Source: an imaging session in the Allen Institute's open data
# A creeping eye changes which cortical cells answer a familiar picture

Some neurons in this mouse's visual cortex seemed to lose their favourite picture. They answered it strongly, faded over a few minutes, and then came back at full strength, while other neurons did the reverse. The picture had been familiar for 33 sessions and no reward was on offer. What was changing was the eye. As the mouse ran, its gaze slid sideways at about a degree a minute and then jumped back, and roughly half of the picture-driven cells followed.

Cells in the upper layers were the most sensitive to this slide, and deeper cells seemed to tolerate it better. At both depths, picture responses weakened when the mouse stopped running. Through both kinds of change, the population as a whole still identified the picture.

## The circuit and the experiment

The primary visual cortex (V1) receives the retinal image through the thalamus and passes it to neighbouring areas, including the lateromedial area (LM). Each excitatory neuron responds to patterns within a limited patch of the retina, its receptive field. Inhibitory neurons and arousal signals set how strongly it responds.

The mouse was a five-month-old male whose excitatory neurons made GCaMP6f, a protein that brightens when a cell fires. A two-photon microscope followed 309 cells in five thin planes about 11 times a second. The 234 "upper" cells lay in layer 2/3, at 69 and 177 µm below the surface in V1 and 175 µm in LM. The 75 "deep" cells lay at 373 µm in both areas, probably in layer 4 or upper layer 5. Responses are given as percent brightening, with the glow of the surrounding axons and dendrites subtracted.

The mouse had been trained to lick for water when one picture changed to another. This was its first session of watching these pictures with the spout withdrawn. For an hour, eight natural pictures flashed for a quarter of a second each, with half a second of grey between flashes. Each picture repeated in a series before another replaced it. There were 350 such changes, and 209 flashes were left out. Five minutes of grey came before and after, and a 30-second film played ten times at the end.

Although it had nothing to earn, the head-fixed mouse ran during 85% of the flashes, typically at 31 cm/s, and covered about 920 metres. It took two sustained rests, of about one and a half and six minutes.

Below, a cell is "driven" if it distinguished the pictures and brightened by more than 10% to its best one on trials not used to choose that picture. There were 94 such cells. Another 165 stayed under 3% and are called "quiet".

## A few degrees of gaze exchange one set of cells for another

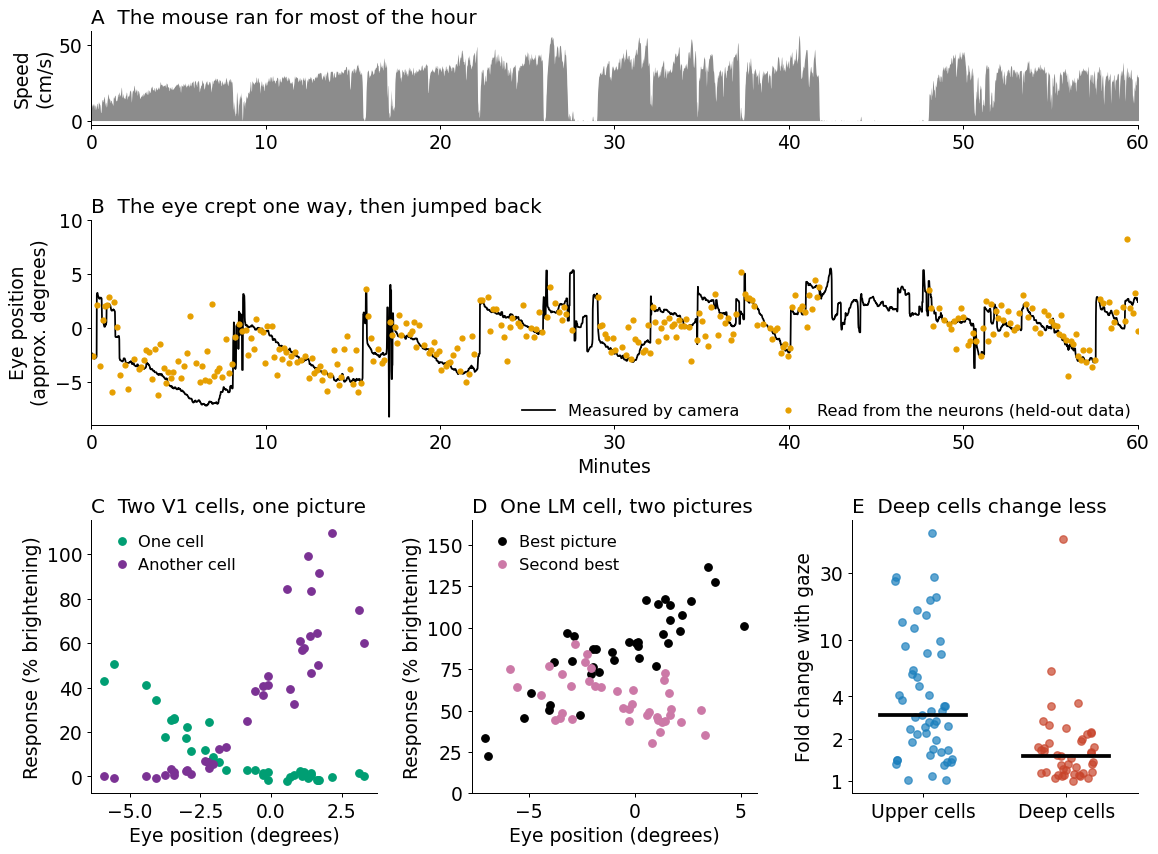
During steady running the eye went as long as 6.8 minutes without a detectable saccade, or rapid jump. In nine of eleven long stretches it crept clearly in the same horizontal direction. Saccades, often at a break in the running, brought it back (panels A and B). The outer quarters of its range lay roughly 7° apart. Angles are approximate, being estimated from the size of the eye in the video.

Eye position predicted the responses of 54 of the 94 driven cells. When the eye record was shifted in time, typically three cells passed the same test, and never more than 14. In the 54 cells, gaze and elapsed time together predicted a median 46% of the variation from one series of flashes to the next, against 27% across all driven cells. In the gaze-sensitive group, gaze alone typically predicted about a quarter, time alone almost none and running speed none.

Panel C shows two V1 cells that preferred the same picture, with one dot for each series of flashes. One brightened by 31% at one end of the eye's range and not at all at the other. The second went from 1% to 72% over the same range. Overall, 29 cells gained in one direction and 25 in the other, and the summed response of all driven cells differed by only 2%.

The likely mechanism is that the creep carries edges and textures into some receptive fields and out of others. A general change in a cell's excitability, or in its focus under the microscope, would affect all its responses alike. Instead, among 41 cells that answered two pictures, the effect of gaze on one picture was unrelated to its effect on the other (correlation 0.05). The LM cell in panel D gained for one picture as it lost for another.

The change could also be abrupt. Five clean saccades fell in the middle of a series while the mouse ran. Within seconds, responses moved in the direction predicted from the rest of the hour in 28 of the 29 cases where a sizeable change was expected. Gaze also kept its predictive value in 45 of the 54 cells after allowing for pupil size, speed, brain movement and time since the last saccade.

The population thus carried both what the picture was and where it fell on the retina. Given the picture, the driven cells revealed eye position with a median error of about 1° (correlation 0.76; orange dots in panel B). Yet a readout of picture identity learned from all cells at one end of the eye's range was 98–99% correct at the other. A preprint on marmoset V1 similarly attributes most variation in responses to flashed pictures to small eye movements (bioRxiv 2026, PMC13738441). Here the movement was slow enough to be mistaken for a change in the circuit itself.

Gaze did not explain everything. After allowing for it, 24 cells still fell and 11 rose more than twofold between the first and last 20 minutes. Unlike the gaze effects, these trends tended to affect a cell's two best pictures alike (correlation 0.6), and they partly followed its baseline brightness (correlation 0.40). A slow shift of focus probably contributed, so they are weak evidence of plasticity.

## Deep cells appear broader and steadier than upper cells

Depth separated the cells more clearly than area did. Pictures drove 24% of upper cells in V1 and 19% in LM, against 52% and 61% of deep cells. The planes held broadly similar numbers of driven cells, however, from 12 to 28 each. What the deep planes lacked was quiet cells, of which only 15 were found there, against 150 above.

The driven cells themselves also differed. Of the 51 in the upper layers, 43 answered just one picture, with no other reaching half its effect. Only 22 of the 43 driven deep cells were that exclusive.

Across the eye's range, the median upper cell's response changed 3.0-fold and the median deep cell's 1.5-fold (panel E above). Weak responses inflate such ratios, but among strongly responding cells the difference remained, at 2.0 against 1.5. During running, the median deep cell gave a detectable response to 87% of the flashes of its best picture, and the median upper cell to 61%.

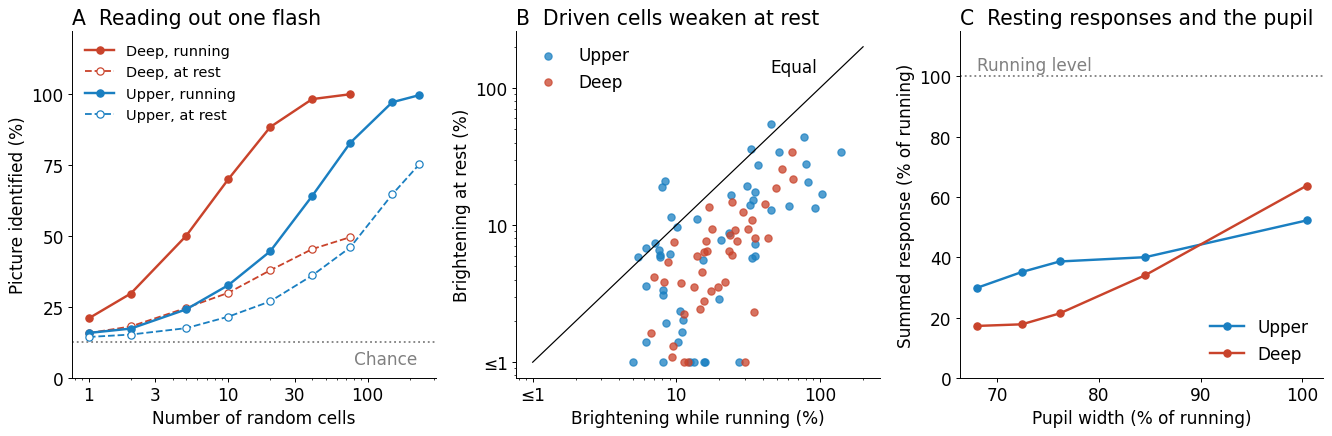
Few deep cells were needed to name the picture from a single flash (panel A). During running, 20 random deep cells were right 88% of the time, where chance is 12.5%. Twenty upper cells reached 45%, and it took 150 to reach 96%. Most of that gap came from the many quiet upper cells: 20 driven cells scored 97% in the deep planes and 85% in the upper ones, and all 51 driven upper cells scored over 99%. Eight well-chosen cells from either depth, one for each picture, scored 97%.

A plausible explanation is that upper cells sit far below firing threshold and need a close match to their preferred pattern, so a small displacement turns them on or off. Deep cells may pool more inputs or sit nearer threshold. There is also an optical rival. The deep images were much blurrier, which hides quiet cells and can merge neighbours into one broadly tuned signal. The depth difference is therefore less secure than the gaze effect.

## Rest removes about three fifths of the picture response

When the mouse stopped, the median driven cell kept only 34% of its running response (panel B above). Sixty-six cells weakened significantly, including 40 of the 43 deep cells, and just two strengthened. Because most flashes came during running, the driven group is biased towards cells that favour it. Choosing cells equally from both states gave about 40%, and even cells chosen for responding at rest were only about half as strong there.

The loss appeared in both rests, reversed when running resumed, and was unchanged when eye position was matched. Speed hardly mattered: responses were about as large below 10 cm/s as above 40.

Responses could partly recover without running. In the stationary mouse, the summed deep response climbed from 17% of its running size when the pupil was narrowest to 64% when it was widest (panel C). Upper cells recovered less, from 30% to 52%. Arousal therefore probably explains part of the loss, especially in deep cells, though a wide pupil did not restore the running level. The eyelids and pupil did narrow at rest, so less light reached the retina. But during running the pupil widened by 28% over the hour with no rise in the summed response, which argues against light alone.

Small groups of cells suffered most. Forty deep cells identified 98% of flashes during running and 45% at rest, or 62% with a readout learned at rest. All 309 cells together fell from 100% to 90%. The state of the animal was harder to read than the picture: telling running from rest was 65% correct with 20 random cells, 80% with 75 and 91% with all, where chance is 50%.

Better coding during running is known from other mice and has been attributed to more reliable single-cell responses (Nature Communications 2022, PMC8967903). Acetylcholine and noradrenaline, acting on thalamus and cortex, are likely causes, although neither was measured here.

## Quiet cells fall quieter with running, and half answer the film

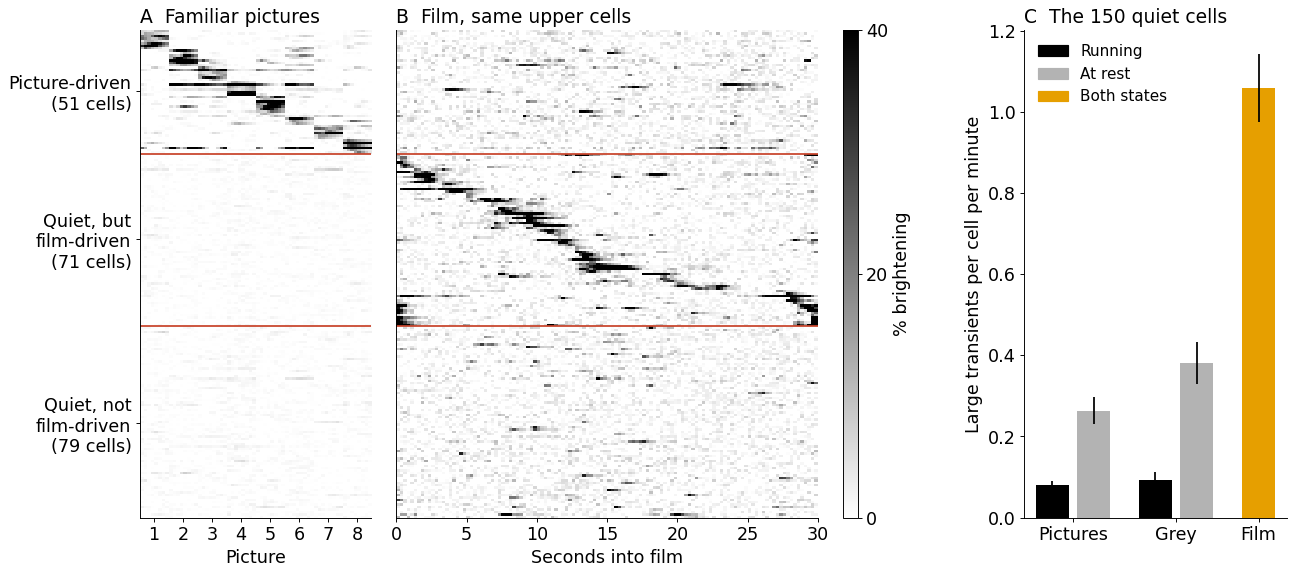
Nearly two thirds of upper cells, 150 of 234, all but ignored the familiar pictures. Running affected this group in the opposite way to the driven cells. The average quiet cell produced a large transient, a brightening of more than 40%, once every 13 minutes during running and once every four minutes at rest (panel C). Seventy-seven cells were more active at rest and 46 less.

The same contrast appeared on the final grey screen, with 0.09 transients per minute during running and 0.38 at rest, so the pictures were not what suppressed these cells. The transients had the fast rise and slow decay expected of firing. Running therefore strengthened the few cells that matched the stimulus while quieting the background. A likely explanation is that the aroused cortex has stronger inhibition and fewer of the slow voltage swings that occasionally push an undriven cell over threshold.

The film showed that many quiet cells were fully visual. Although the mouse watched it mostly at rest, their transient rate rose to four times its resting level with pictures and 13 times its running level. Of the 150 cells, 71 responded at repeatable moments (panel B, ordered on half the showings and displayed for the other half). Their median peak was 45%, and they spent only about 0.75 seconds of the film above half that peak. In contrast, only 8 of the 51 picture-driven upper cells were driven by the film. This separation is exaggerated because a cell had to be active at some time to be found at all.

It is tempting to conclude that training had silenced the quiet cells, since familiar pictures are known to recruit fewer cells than new ones in this task (eLife 2020, PMC7043888). This session does not require that explanation. A single picture strongly engaged 2.2% of upper cells, and an equally long slice of film engaged 2.6%. The film seems to have reached more cells mainly by offering more patterns, although the mouse rested through its first six showings, which understates its power.

Eighty-six cells, 28% of the whole sample, were quiet to the pictures and not driven by the film. Of these, 74 produced at least three large transients during the session. Most were living cells whose preferred pattern probably never appeared.

## One neuron makes a whole plane seem to notice a missing flash

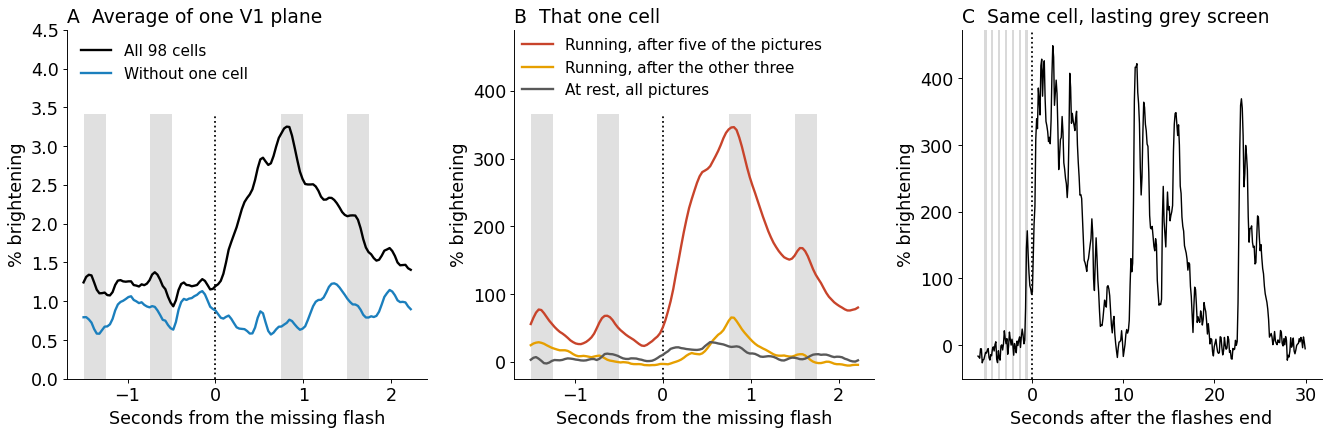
When a flash was left out, the average activity of the V1 cells at 177 µm more than doubled, as if the circuit had detected a broken expectation. One cell out of 98 produced the entire rise (panel A; grey bars mark flashes). Across all planes, 20 cells were reliably more active during omissions than during flashes, but only five by more than five percentage points.

During running, this exceptional cell brightened by 203% on average in an omission, against 19% over the same interval after an ordinary flash. The surrounding tissue changed by only about 3%. Its response depended on which picture had been showing, ranging from 18% to 435% (panel B). It also depended on state: large responses followed 100 of 176 omissions during running and 2 of 30 at rest.

Its behaviour between ordinary flashes suggests a mechanism. After five of the pictures, the cell began to fire late in the grey gap and was cut off when the next picture arrived. Across the eight pictures, the size of that aborted start predicted the omission response almost exactly (correlation 0.98). When the flashes ended for good, it stayed active for about five seconds and then burst repeatedly on the unchanging grey screen (panel C). It had also burst on the opening grey screen, before there was any flash to miss.

This looks like a cell that is suppressed by pictures and rebounds after certain ones, so that an omission simply lets it finish. Electrical recordings in the same task likewise found that visual cortical firing ramps through an omission without interruption (Science Advances 2025, PMC12094227). One class of inhibitory neuron, the VIP cell, also ramps between familiar pictures (eLife 2020, PMC7043888). VIP cells can free excitatory neurons from inhibition, and it is a guess that they release this one.

## A third of driven cells answer after the picture has gone

Driven cells fell roughly into two groups by their timing. Sixty responded while the picture was on, reaching half their peak at a median of about 110 ms. Thirty-four responded after it had gone, at a median of about 360 ms. Late cells made up 12 of the 21 driven cells at 177 µm in V1, but there were only four in the V1 planes above and below combined. The grey gap thus carried its own picture-specific activity. Late cells may be driven by the removal of the picture or by release from inhibition.

Both groups weakened as a picture repeated, with no consistent difference between them. By the fifth to tenth flash, the median cell kept about 85% of its first response to its best picture, after allowing for the indicator's afterglow, or about 45% on a measure that emphasises bursts. During running, a changed picture evoked 1.5 to 2 times the summed activity of a repeat, with no lick or reward involved. At rest this advantage was not detectable in the cell bodies, though it persisted in the surrounding tissue and only 43 changes could be compared.

Adaptation of the inputs that each picture uses would explain the decline, and would let a new picture stand out by arriving through fresh ones.

## What one session can support

These measurements come from one mouse, and the resting results rest on about eight minutes of pictures. Nothing was manipulated, so the mechanisms are interpretations. Without an untrained animal or new pictures, the contribution of learning is unknown, as is the reason the eye crept.

The session does show that much of what looks like unreliability in these neurons has identifiable causes. Eye position helped decide which cells answered a picture, and the animal's state set how strongly they answered. A downstream neuron listening to one upper-layer cell could lose a familiar picture within minutes. One listening to a few dozen driven cells in the running animal would rarely lose it.

